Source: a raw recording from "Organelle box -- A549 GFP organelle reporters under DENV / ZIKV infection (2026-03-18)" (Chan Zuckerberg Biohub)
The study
Live A549 human lung adenocarcinoma cells, each well carrying one GFP-tagged organelle marker (six markers in all), were imaged in 3D every 6 h on a spinning-disk confocal in two uninfected wells, one Dengue-virus-infected well and one Zika-virus-infected well. The collection allows organelles and cell shape to be compared over time with and without virus.

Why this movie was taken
It is one field of uninfected control well A5, one of 16 uninfected fields with this marker (wells A5 and B5), to be set beside the infected fields. It was not chosen for any event. Left: GFP-tagged ATP1B3, a plasma-membrane marker, as a maximum projection that may not span the whole cell depth; gamma 0.7, fixed contrast, brightest parts can saturate. Right: label-free phase of the same field, one plane, reconstructed from brightfield. There is no nuclear or infection channel. Only 4 frames, at 0, 6, 12 and 18 h after the first; 0.353 µm per pixel. Cells can move, divide or detach unseen between frames, so following individuals is uncertain. Bleaching, drift and focus are not corrected. Fields of one well may overlap and are not independent replicates.

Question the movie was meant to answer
Without virus, do the number, shape and arrangement of the cells and the distribution and brightness of the ATP1B3 signal change over 18 h, and if so how?

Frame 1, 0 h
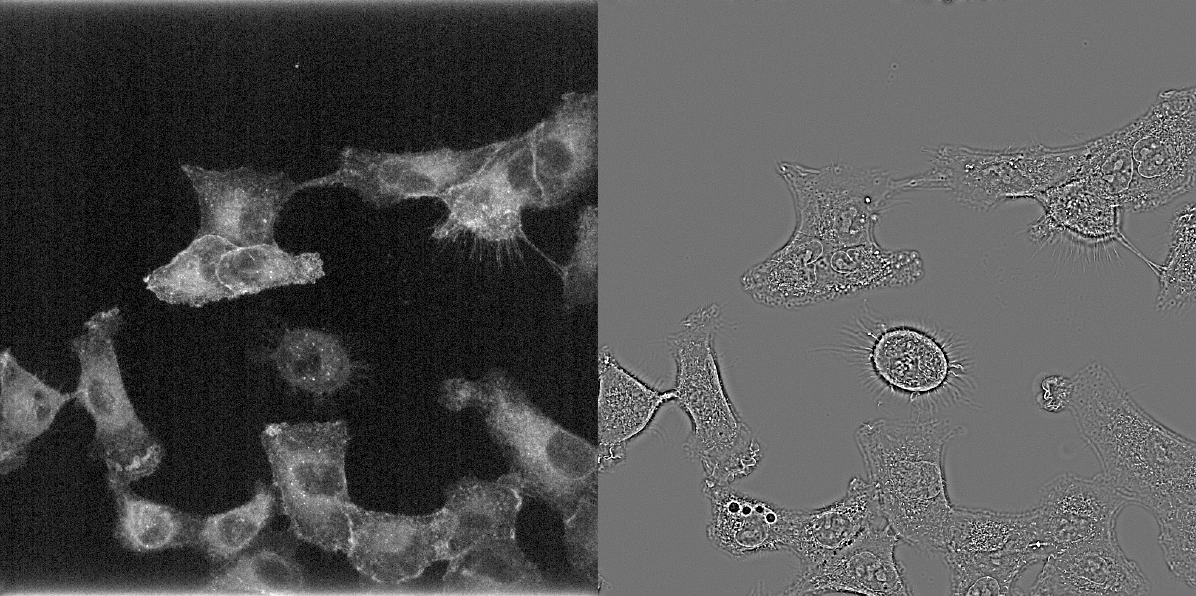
These A549 cells, an epithelial-like lung carcinoma line, carry GFP on ATP1B3, the β3 subunit of the Na⁺/K⁺-ATPase. In other work, β subunits pair with the catalytic α subunit in the ER and help it mature and reach the surface, where the pump exports three Na⁺ for two K⁺ per ATP. GFP therefore reports where the subunit is, not how hard the pump works. The uninfected baseline asks how growth and movement alone alter cells and marker over 18 h.

The culture is now sparse: about twenty cells, whole or partial, form chains and small clusters around open substrate. ATP1B3 outlines cell contacts, where two membranes lie together, and brightens in ruffled edges, where folded membrane crowds into one optical section. The elongated cell at the left has such ruffles at both ends, so it has probably not settled on one direction of travel. Diffuse signal over cell bodies comes from surface membrane and internal pools, which a maximum projection does not separate; puncta are probably endosomes or secretory carriers, and nuclei appear as dimmer ovals.

One isolated cell is rounded, with radiating fibres that probably still anchor it. It could be preparing to divide, respreading or detaching; without a DNA marker, this frame cannot decide.

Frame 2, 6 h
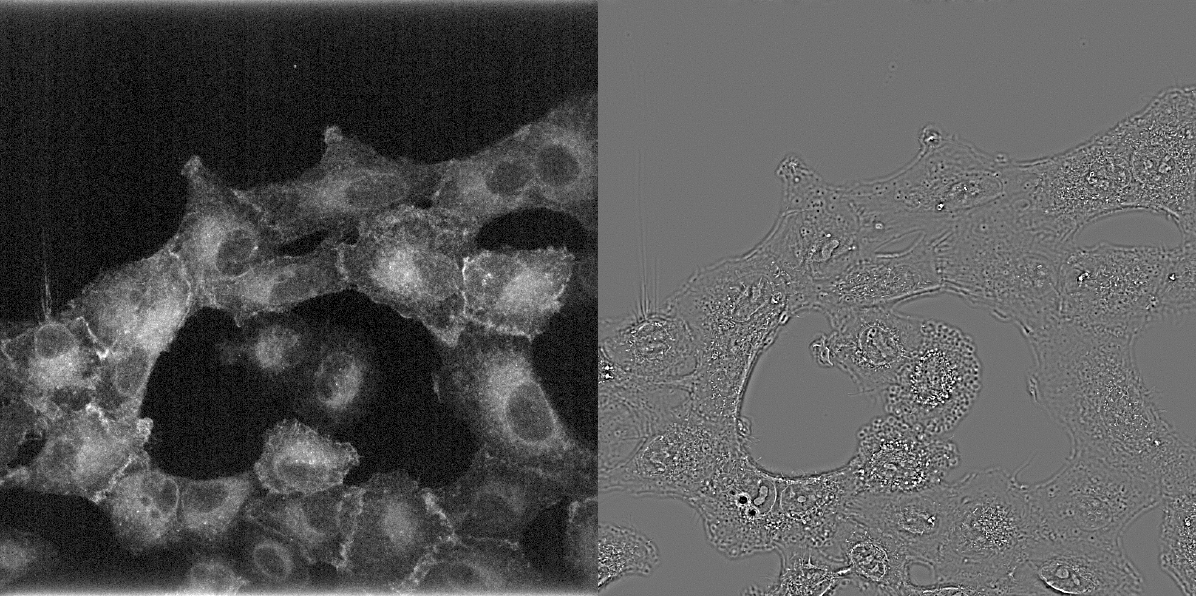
The cells have turned scattered chains into a connected sheet that encloses bare substrate, and they now cover nearly 60% of the field instead of about 40%. About twenty-seven are visible, up from twenty-two. A549 cells divided about every 21 h in one study [PMC4964947], so division alone could supply the increase, but none was caught and cells may also have crawled in. A cell with large dark vacuoles, four in the first frame and two in this plane now, is probably still beside the same neighbour; a thin gap between them has become a smooth shared border. Long straight fibres behind a cell at the left suggest that its edge has recently pulled back.

Other new neighbours share jagged, ATP1B3-rich borders. In other cells, β1 subunits on facing membranes bind each other and promote adhesion [PMC6539428]; whether β3 does so is not shown here, and overlapping membranes would also look brighter. Many cells have a stronger patch beside the nucleus, probably Golgi or recycling endosomes, or simply thicker cytoplasm.

The isolated rounded cell is gone; two dim, spread cells lie near its place. They could be its daughters, or that cell respread beside a newcomer. Each has about as much detectable ATP1B3 as the rounded cell had, and about a third of a bright neighbour's, which fits shared low expression without proving kinship. Phase shows their bodies extending well beyond the detectable GFP and bridging the bare patch.

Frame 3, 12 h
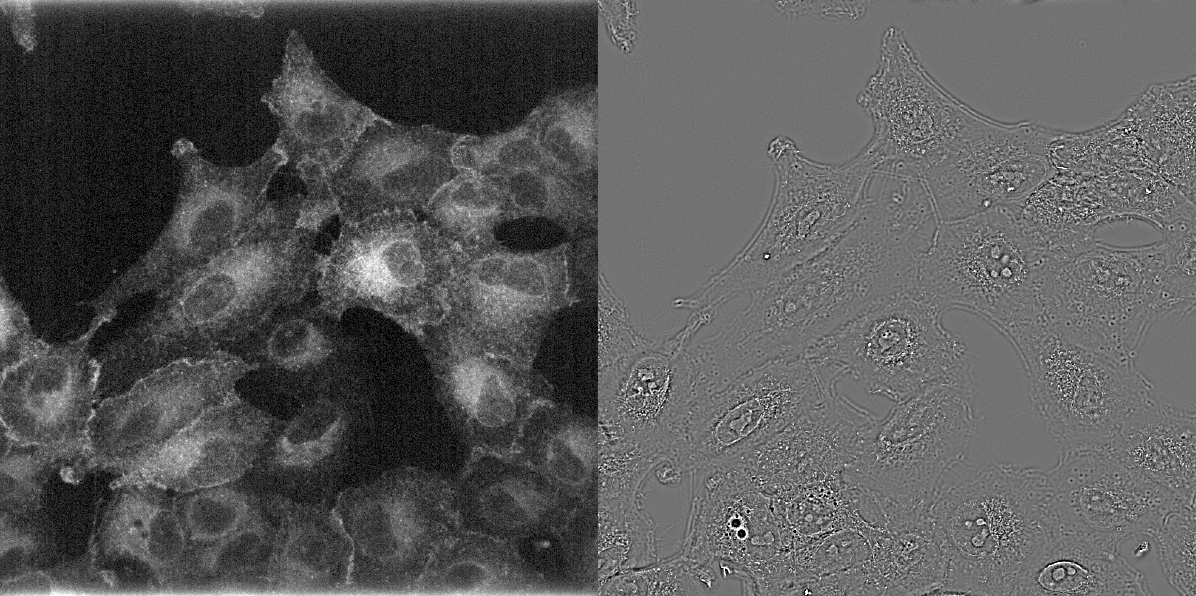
The sheet is filling its own gap unevenly: of the two openings left beside the dim cells, one has closed to a small notch, while the other has lost only about a fifth of its area. Two elongated cells, side by side, now lie where the nearly closed opening was; they could be sisters or migrants. Part of the outer left margin has pulled inward over the same interval, so redistribution probably explains much of the closure. Roughly 32 cells are now visible, so division may contribute, but none was caught. A tapered cell at the sheet's outer margin extends onto open substrate, and the edges of two new cells have crossed into the field opposite it, so immigration has begun.

The two dim cells have flattened and lost their frothy margins. Their detectable ATP1B3 still hugs the nucleus, although phase shows broad cell bodies. Continued dimness favours low expression, with thin outer membrane too faint to detect. Nuclear rims in several cells fit an ER pool of new subunit, although stacked membrane could contribute.

Borders have rearranged, and one cell has a brighter juxtanuclear patch, from more internal protein or greater thickness. Typical brightness within cells shows no rise.

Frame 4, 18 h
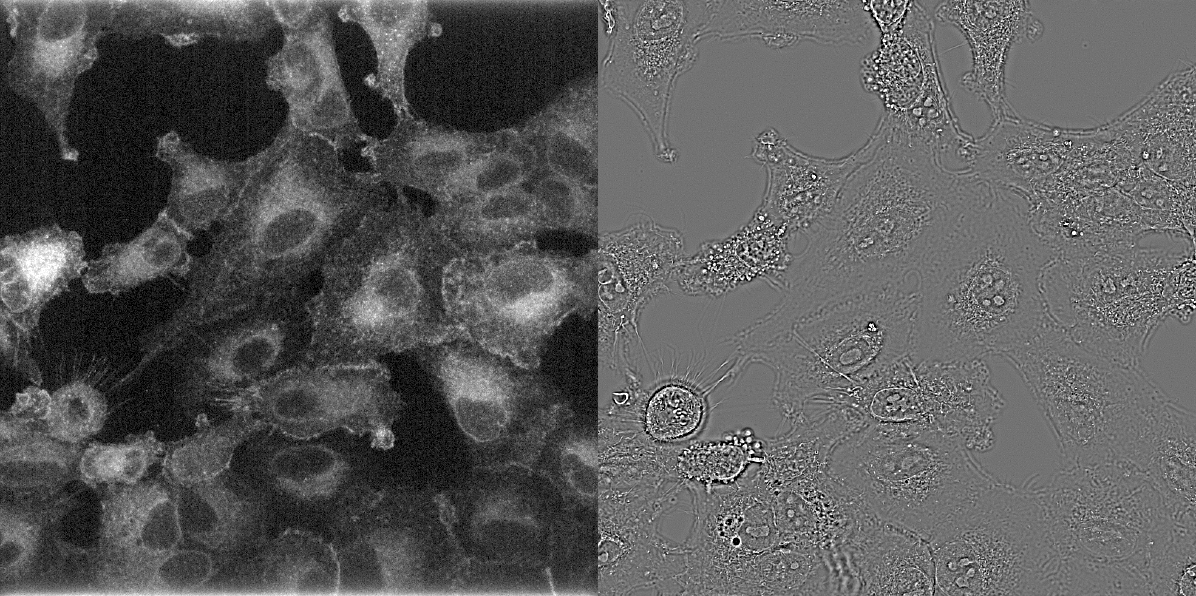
The sheet is remodelling rather than simply closing. A new gap has opened along the left side, where contacts present at 12 h have parted, while a cell now covers the small notch. That cell is wedged between the two dim cells, with ATP1B3-positive fibres pointing back toward the new gap. Its nucleus resembles that of one elongated cell from 12 h; if it is the same cell, it moved about 55 µm, so migration out of the area probably helped open the gap. Short, ruffled cells border the gap, and a broad cell stretches a thin process across it. The arrivals at the upper margin have moved further in and some now touch the sheet; one has pushed a long process with a ruffled tip about 40 µm further onto open substrate. Roughly 35 cells are visible, so immigration and division both remain plausible.

At the gap's lower edge, a cell has rounded up, with ATP1B3-positive fibres radiating from it. These are probably retraction fibres, membrane tethers left at old adhesions. Mitotic rounding is plausible, but interphase cells losing adhesion form them too [PMC10165398]. A compact, blebbing neighbour could be respreading or dying.

The brightest ATP1B3 is in a compact cell at the left margin, where thickness or higher expression could explain it. The cell with the brightest patch at 12 h has probably dimmed again as it spread. Flat cells stay dim, and typical brightness within cells is unchanged. Uninfected cultures can therefore round, bleb and lose contacts too.

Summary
The uninfected A549 culture behaves as a loosely attached, motile epithelial sheet: cells spread, crawl, and make and break contacts while ATP1B3 marks surface and internal membrane. At 0 h, about twenty cells form chains and clusters with ruffled edges, and one isolated cell is rounded. By 6 h the cells have joined around bare substrate, with jagged, ATP1B3-rich borders; two dim cells lie where the rounded cell had been. By 12 h the enclosed bare area has roughly halved: one opening is nearly closed and the other only slightly smaller, while the first cell edges have crossed the upper margin. By 18 h contacts along the left side have opened, the arrivals from above have advanced, and another cell has rounded with radiating fibres beside a blebbing one. About 35 cells are then visible. Division and immigration could both contribute, but neither frame spacing nor markers separate them. ATP1B3 stays at borders and ruffles and in diffuse and juxtanuclear pools, probably Golgi, endosomes or ER. Its location does not report pump activity.

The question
Partly. Visible cells, whole or partial, number about 22, 27, 32 and 35 at the four times. Division every 21 h, reported for A549 elsewhere [PMC4964947], would take 22 to about 40, so division could account for the rise; but partial cells and migration make this a poor measure of proliferation. Shape and arrangement clearly change: cell cover rises from about 40% to 80% of the field, chains become a sheet by 6 h, the gap shrinks unevenly by 12 h, and a new gap opens by 18 h, when rounded and elongated cells coexist with flat ones. Three other uninfected fields also filled in. ATP1B3 redistributes as contacts change; juxtanuclear patches are already prominent in many cells at 6 h and vary afterwards. Total signal rises with cell cover, but the median within cells falls about 13% by 12 h and then holds, with no consistent direction across the other fields. Flattening, focus, bleaching and saturation could all affect it. One field cannot represent all control wells.

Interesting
1. Two dim cells replace the rounded cell by 6 h and remain dim for the next 12 h. Each has about as much detectable ATP1B3-GFP as the rounded cell and about a third of a bright neighbour's at 6 h. They could be daughters sharing low expression. Moderate confidence; migration or respreading remains possible, and projection may miss part of a tall rounded cell. Imaging every 10 minutes with a DNA marker would test this, and sorting dim and bright cells would show whether expression level is inherited.

2. The cell with large, sharply outlined vacuoles seems recognisable throughout, beside what is probably the same neighbour. It shows four at 0 h, two of similar size (about 2–3 µm) at 6 and 12 h, and one with a cluster of smaller ones at 18 h. GFP is excluded from them at 6 and 12 h. Fusion, secretion, breakdown or movement out of the plane could explain the loss; they might be fluid-filled endolysosomes or lipid droplets. Low confidence, since phase shows one plane. Lipid and lysosome dyes in full stacks would distinguish them.

3. Juxtanuclear ATP1B3 varies strongly between neighbours from 6 h on, and probably within one cell: its patch brightens at 12 h and dims by 18 h as it spreads. Cells may differ in synthesis, ER exit or recycling, or shape alone may change the signal. Moderate confidence in the variation, low in its cause. Golgi and endosome co-labels, antibody labelling of surface ATP1B3 and a cytoplasmic volume marker would separate trafficking from thickness.

